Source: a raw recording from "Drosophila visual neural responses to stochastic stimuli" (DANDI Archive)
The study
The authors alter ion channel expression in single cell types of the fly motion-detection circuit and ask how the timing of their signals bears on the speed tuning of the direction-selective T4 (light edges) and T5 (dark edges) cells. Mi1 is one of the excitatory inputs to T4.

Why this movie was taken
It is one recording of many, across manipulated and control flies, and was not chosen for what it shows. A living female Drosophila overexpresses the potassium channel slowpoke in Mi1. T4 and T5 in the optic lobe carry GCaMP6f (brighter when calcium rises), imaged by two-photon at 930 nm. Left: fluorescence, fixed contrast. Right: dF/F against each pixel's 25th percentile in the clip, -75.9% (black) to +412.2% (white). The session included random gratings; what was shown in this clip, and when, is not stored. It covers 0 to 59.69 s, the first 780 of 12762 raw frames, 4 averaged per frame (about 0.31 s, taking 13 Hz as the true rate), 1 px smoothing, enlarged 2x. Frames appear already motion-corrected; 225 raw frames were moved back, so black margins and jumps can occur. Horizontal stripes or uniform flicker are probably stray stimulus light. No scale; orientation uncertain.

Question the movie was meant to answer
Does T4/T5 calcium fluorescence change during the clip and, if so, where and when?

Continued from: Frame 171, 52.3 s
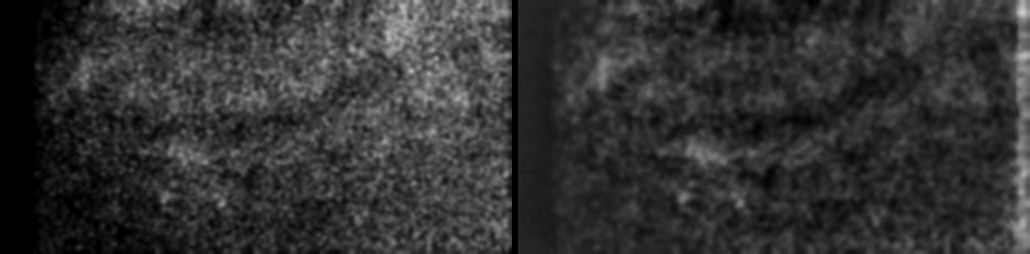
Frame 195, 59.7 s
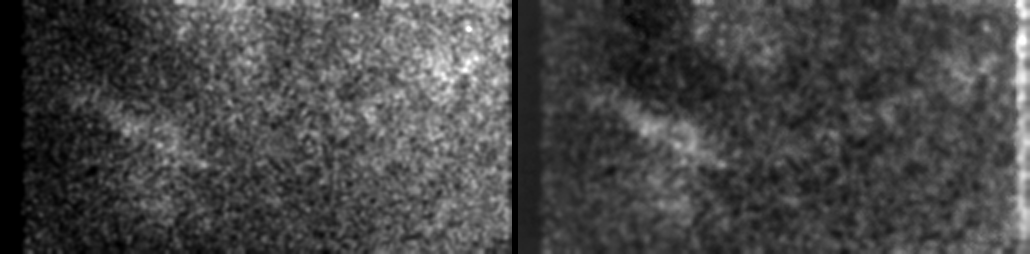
A stretch of T4/T5 processes along the gap's border may carry a brief calcium signal at 54.5 to 54.8 s, between two large brain displacements. At 53.5 s the tissue has moved and an unlabelled area opens, so the compact deep spot seen then cannot be called active. The far part of the arbor is diffusely bright by 54.2 s, and at 54.5 s the border there is intense. By 54.8 s the gap is crisp and the stretch is already softer, and by 55.1 s it is faint although the gap remains recognizable. That favours some calcium, but other flies recorded the same way are quiet then and the margins jump, so focus may contribute much. The small patches at 57.2 s are weak.

By 58.5 s the gap is lost and the unlabelled area returns. At 59.4 s a compact bright spot appears beside the weakly labelled side, and at 59.7 s a slanted band arrives with another plane. Several other flies brighten again from about 58 s, so a new stimulus may contribute, but here activity and newly exposed neurites cannot be separated. Overall, T4/T5 calcium crosses the arbor in one direction at about 11 to 13 and 23 to 26 s, and in the other at 33 to 36 and 46 to 48 s, in step with other flies. Two speeds cannot be compared and no control is matched, so slowpoke's effect stays unknown.

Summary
T4 and T5 compute motion direction by comparing differently timed inputs from neighbouring points in visual space; Mi1 helps excite T4. From other work, their columns are retinotopic and their axons form four direction-tuned lobula plate layers (PMC5582866). GCaMP6f reports calcium in T4/T5, so any effect of slowpoke in Mi1 would appear only indirectly.

Bright patches crossed the arbor four times: away from the weakly labelled side at about 11 to 13 s (during brain movement, so less certain) and 23.4 to 26.2 s, and toward it at 32.9 to 35.7 and 46.2 to 48.0 s. They moved at roughly 0.25 to 0.35 field widths per second, while tissue landmarks, where they could be followed, moved far less. The third sweep ran through an almost motionless plane. These are probably calcium waves through successive columns as edges pass. Other patches rose and faded in place, notably at about 28 to 31 and 36 to 38 s.

The brain also moved repeatedly, notably at 6 to 9, 12 to 14, 17 to 24, 48 to 50 and 53 to 59.7 s, carrying different neuropil through focus. The clump at 17.8 s was therefore probably mainly dense label. At 31.7 s the arbor was dim and diffuse, partly through defocus.

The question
Yes. T4/T5 fluorescence changes, locally and in four travelling episodes, most securely at 32.9 to 35.7 s along the thin border of the dark gap. Other flies of the same set, manipulated and control, show patches crossing in the same directions at the same times, though not every fly shows every sweep clearly. The sweeps therefore probably follow a shared moving stimulus, even though its record is missing. The brief stretch at 10.2 s also has counterparts in other flies. The patches at 28 to 31 s and the fading pair at 39 to 44 s lack clear ones, so those may be spontaneous or particular to this fly. Changes at 17.8 s cannot be separated from displacement, nor can those at 59.7 s, although other flies brighten then. A slow general rise after about 10 s and again after 33 s also brightens unlabelled areas, so it is probably stray screen light. Nothing here can be assigned to slowpoke, and T4 is not separated from T5.

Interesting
1. The two sweep directions occupy different layers. Sweeps toward the weakly labelled side follow the gap's border; those away from it lie deeper, and the same split is seen in several other flies. Neighbouring layers with opposite preferred directions would explain this. Confidence is high for the split, moderate for direction tuning, and low for which lobula plate layers they are. Timed edges in four directions with an anatomical stack would test it.

2. The background light rises around the first and third sweeps and falls around the second and fourth. The first of each pair could be a light edge, favouring T4, and the second a dark edge, favouring T5. Confidence is low to moderate. If right, slowpoke in Mi1 should alter the first and third responses more. Stimulus logs and edges at several speeds, in this genotype and in controls, would test it.

3. The brain leaves and revisits similar planes, as when the clump and strand seen at 22 to 23 s apparently return at 48.6 s. Bouts of proboscis, gut or leg movement could cause this and perhaps alter visual gain. Confidence is high for motion, low for its cause or any gain effect. Filming behaviour during imaging, then comparing responses within matched planes, would test both.

